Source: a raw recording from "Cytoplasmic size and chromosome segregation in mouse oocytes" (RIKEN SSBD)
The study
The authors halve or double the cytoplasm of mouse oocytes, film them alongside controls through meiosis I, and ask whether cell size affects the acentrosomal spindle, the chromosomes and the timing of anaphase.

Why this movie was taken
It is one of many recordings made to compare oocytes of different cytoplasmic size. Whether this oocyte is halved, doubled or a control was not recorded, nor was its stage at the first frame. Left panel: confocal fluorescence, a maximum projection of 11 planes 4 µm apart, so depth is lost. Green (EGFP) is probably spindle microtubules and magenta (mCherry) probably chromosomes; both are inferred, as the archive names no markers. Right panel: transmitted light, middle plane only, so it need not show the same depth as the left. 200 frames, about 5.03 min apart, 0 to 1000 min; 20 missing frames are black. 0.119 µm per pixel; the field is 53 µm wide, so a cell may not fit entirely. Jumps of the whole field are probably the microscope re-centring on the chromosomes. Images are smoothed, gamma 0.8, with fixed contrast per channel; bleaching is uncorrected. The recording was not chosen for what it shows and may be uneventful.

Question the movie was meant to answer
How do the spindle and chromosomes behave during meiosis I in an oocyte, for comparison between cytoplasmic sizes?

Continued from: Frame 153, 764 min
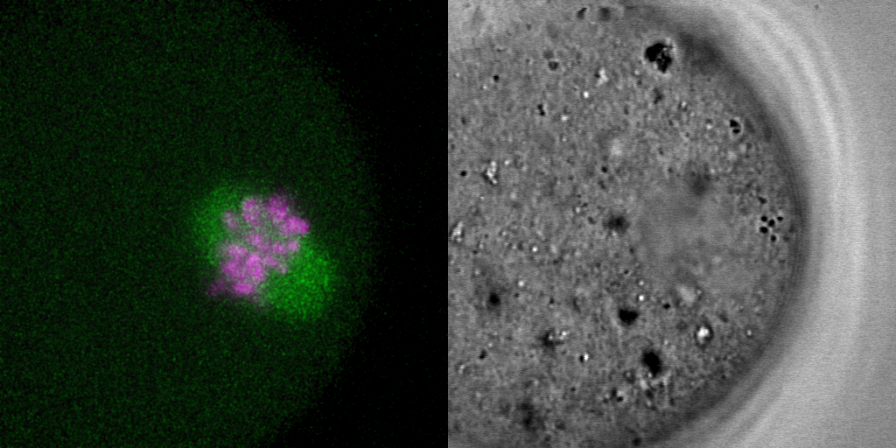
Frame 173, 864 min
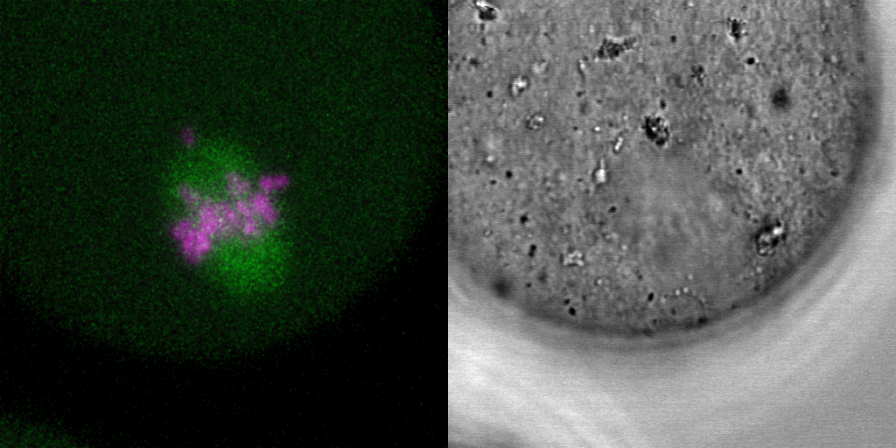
The oocyte keeps its metaphase II plate, but chromosomes keep leaving it. The side view from 799 min, a band about 6 µm thick across a spindle roughly 21 µm long, confirms that the earlier rosette was this plate seen tilted. Small bodies lie off it as they did before the tilt: one stays toward the same end at 799–829 min, and another lies in the opposite half at 799, 849 and 864 min, finally about 10 µm out at the pole. With the plate intact this is not anaphase. Weakened kinetochore attachment, or single chromatids after precocious loss of centromeric cohesion, could explain it; neither is resolved.

The spindle axis turns by about 150°, fastest at 799–829 min, opposite to its shift around the visible outline. Simple in-plane rolling cannot do that, so out-of-plane rolling or spindle rotation within the cytoplasm is likely. The axis now points toward the visible cortex, although cortex above or below may be nearer. No polar body is in view, but the spindle has been followed since the bridge closed, so the stage is metaphase II; Emi2 as its cause is still inferred.

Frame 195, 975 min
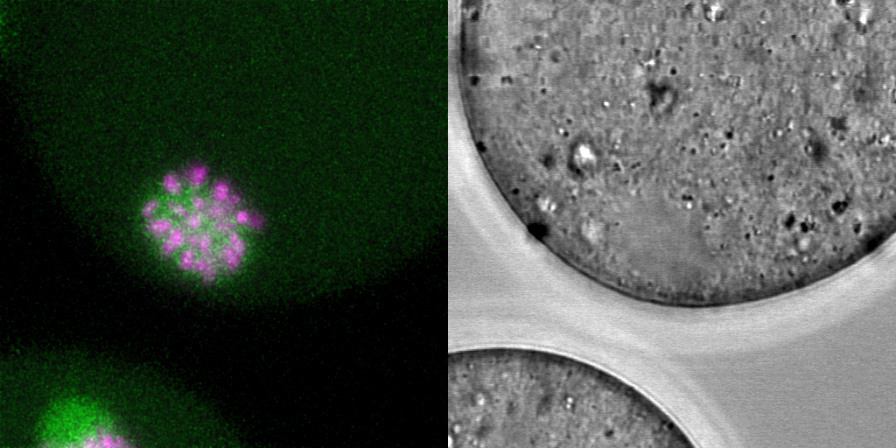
The oocyte still holds its metaphase II plate: no sister sets separate and no second polar body forms. Seen side-on at 920 min, its chromosomes make a compact band about 5 µm thick across a spindle roughly 22 µm long. By 975 min they appear as a rosette about 14 µm across with microtubules among them, the same plate viewed along its axis. Some 16–20 bodies are countable, consistent with the 20 dyads expected after one division, though overlap makes the count approximate.

A small body stays near one pole through most frames from 869 to 930 min, about 10 µm out, so one chromosome or chromatid probably lacks stable biorientation. It cannot be distinguished at 955–975 min; overlap, dimness or rejoining could explain that.

The spindle axis turns by roughly 90° by 955 min, passing parallel to the nearby cortex at 920 min, then tips toward the viewer. The cortex pointing noted at 864 min was therefore transient. Cell rolling or rotation within the cytoplasm remain possible; the sharper outline at 975 min also indicates a new focal depth.

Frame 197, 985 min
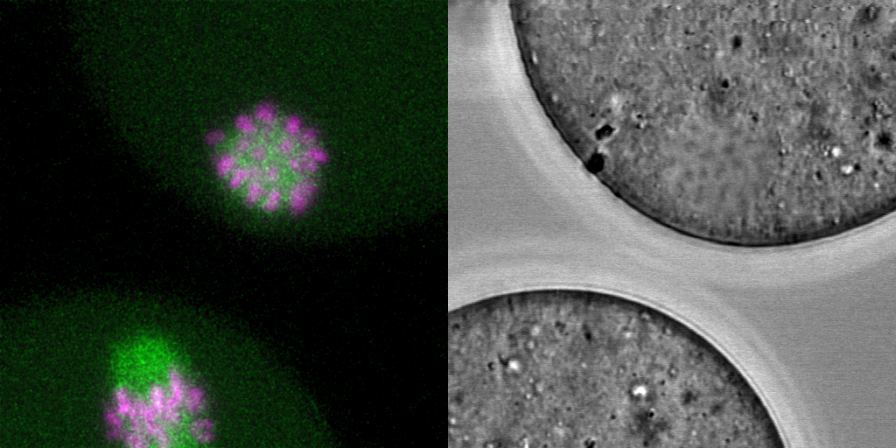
The oocyte still holds its plate, presumably in metaphase II arrest: its chromosomes neither separate nor gather toward a pole. The plate now faces the viewer, with 12 or so bodies rimming a disc about 14 µm across, more lying inside it, and microtubules running between them. In transmitted light, the organelle-free spindle zone looks nearly smooth at 975 min but holds many small dark bodies at 985 min. One optical plane therefore now cuts through much of the plate, strong support for reading the rosette as a plate seen end-on. A dimmer body sits just outside the rim, but whether it is the earlier off-plate one cannot be told.

The neighbouring oocyte has its own spindle, viewed more side-on: a dense, broad microtubule half ends about 5 µm from the visible cortex, and many chromosomes are elongated along its axis, probably under kinetochore tension. Its other half is out of view, so its alignment and meiotic stage remain unknown. Both cells shift together, so this is re-centring rather than migration.

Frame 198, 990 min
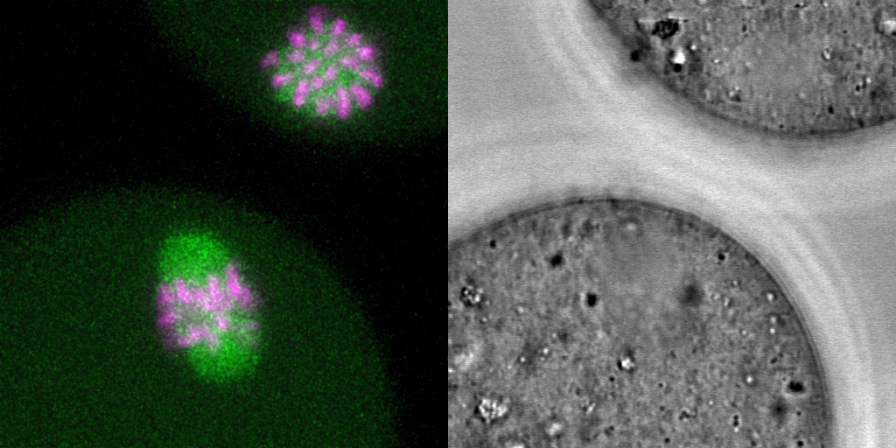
The neighbouring oocyte, now fully in view, also has a bipolar spindle, about 18 by 12 µm, with its chromosomes gathered around the equator and both ends clear. This fills in the half that was hidden at 985 min. The chromosomes form an open ring, about 9–10 µm along the axis, with microtubules in its hollow. Two separating rows in early anaphase could look similar, but the rows join along one side and the spindle is short, so a plate tilted toward the viewer is likelier. The arrest therefore presumably holds here too, although no polar body is visible to confirm meiosis II. One pole still lies about 5 µm from the cortex.

The first oocyte keeps its end-on plate, still about 14 µm across. Its outer chromosomes now appear as radial rods, as expected if they lean along microtubules converging on a pole. The body just outside the rim at 985 min probably belongs to this outer set. Both cells again shift together, through re-centring.

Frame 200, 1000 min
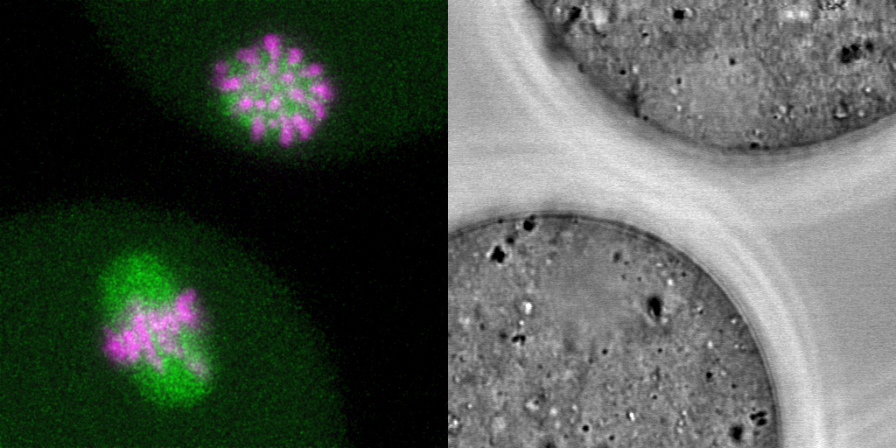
Both oocytes end the recording with their chromosomes still held at metaphase, presumably metaphase II, where Emi2 would restrain APC/C until fertilisation. In the neighbour, the open ring closes by 995 min into one ragged band, roughly 6–7 µm thick at 1000 min, across a spindle about 19 µm long. Early anaphase would have widened any gap between two sets, so this supports my 990 min reading of a tilted plate now turning side-on. A fainter chromosome tail still reaches toward the deeper pole, through residual tilt or incomplete alignment. The other pole stays about 4–5 µm from the cortex.

The first of these two oocytes keeps its end-on plate, about 14 µm across, with radial rods at the rim, rounder bodies inside and microtubules among them. Chromosome overlap prevents a reliable count. It has been followed since its polar body bridge closed at about 578 min, so it has waited some 7 h without separating sisters, the behaviour expected of metaphase II arrest. It is not the oocyte that divided at about 450 min; the neighbour could be that cell, but no polar body or unbroken record shows it.

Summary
A mouse oocyte lacks centrioles, so its spindle is thought to arise from MTOCs and chromatin-driven nucleation, then pull homologues apart asymmetrically. The first oocyte broke down its nucleus at 15–20 min. Microtubules filled the chromosome mass by 80 min, a chromosome belt formed by 126 min, and the spindle elongated by 166 min. Bivalents reached a loose band by about 251 min and stayed aligned until 447 min. Homologues separated by 457 min and lay 27 µm apart at 467 min, one set in a polar body. The oocyte then rolled, so its retained chromosomes were seen end-on as a condensed rosette at 503–538 min, with no nucleus.

From 528 min the view moved to a second, different oocyte in telophase I, and stayed with it. Its bridge thinned and was undetectable at 578 min, a second spindle formed by 593 min, and a plate by 613 min, with no nucleus re-forming. It then held this plate for about 6.5 h without separating sisters, although small bodies repeatedly lay off it. Metaphase II arrest, probably Emi2-dependent, is the likely reason. A neighbour seen from 970 min also held its chromosomes at the equator; its stage is unknown.

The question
The movie answers partly. It shows one complete meiosis I: a microtubule mass (80–126 min), a spindle about 24–26 µm long (166–332 min), slow congression (186–251 min), a plate about 7 µm thick (312–332 min), and anaphase 7.1–7.4 h after breakdown (15–20 and 447–457 min). No laggard was visible at 457–467 min, although projection could hide one. Checkpoint activity was not measured. In the imaged plane the spindle stayed about 6–13 µm from the cell centre with no steady approach to the cortex before anaphase, although depth is lost.

It cannot answer the size comparison alone. There is one recording, and the treatment is unrecorded. The first oocyte's diameter of about 58 µm, like the second's, is smaller than the roughly 70 µm of an oocyte inside its zona in another recording of the set, a volume difference of about 1.8-fold. This suggests, but does not prove, halved oocytes. Later frames concern meiosis II in another cell.

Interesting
1. The polar body's chromosomes scattered along a microtubule strand while its sister oocyte formed a plate (593–623 min). In two other recordings of the set polar body chromosomes also spread among microtubules; in a third they stayed a frayed clump. Polar body cytoplasm may re-enter M phase but lack organised poles or stable attachments. The contrast is clear; the cause is a guess. Test with pericentrin and kinetochore labels plus a Cdk1 sensor, or by injecting oocyte cytoplasm.

2. The second spindle formed about 15–20 min after the bridge became undetectable, against more than two hours after breakdown in the first oocyte. Published mouse oocytes likewise become bipolar within about 0.1 h of entering meiosis II, against 3.4 h in meiosis I, with Prc1 raised in meiosis II (PMC7253481). Old half-spindle microtubules may also be reused. I am confident of the speed, though in one cell only. Photoactivated tubulin would distinguish reuse from new polymer.

3. Small bodies lay off an otherwise intact plate repeatedly from 648 to 930 min, up to about 10 µm out at a pole, beginning about half an hour after the plate formed. They could be unattached dyads or single chromatids after early cohesin loss, possibly promoted by hours of imaging. I am fairly sure they were off the plate, unsure what they were. Chromosome spreads with kinetochore staining, compared with unilluminated oocytes, would tell.

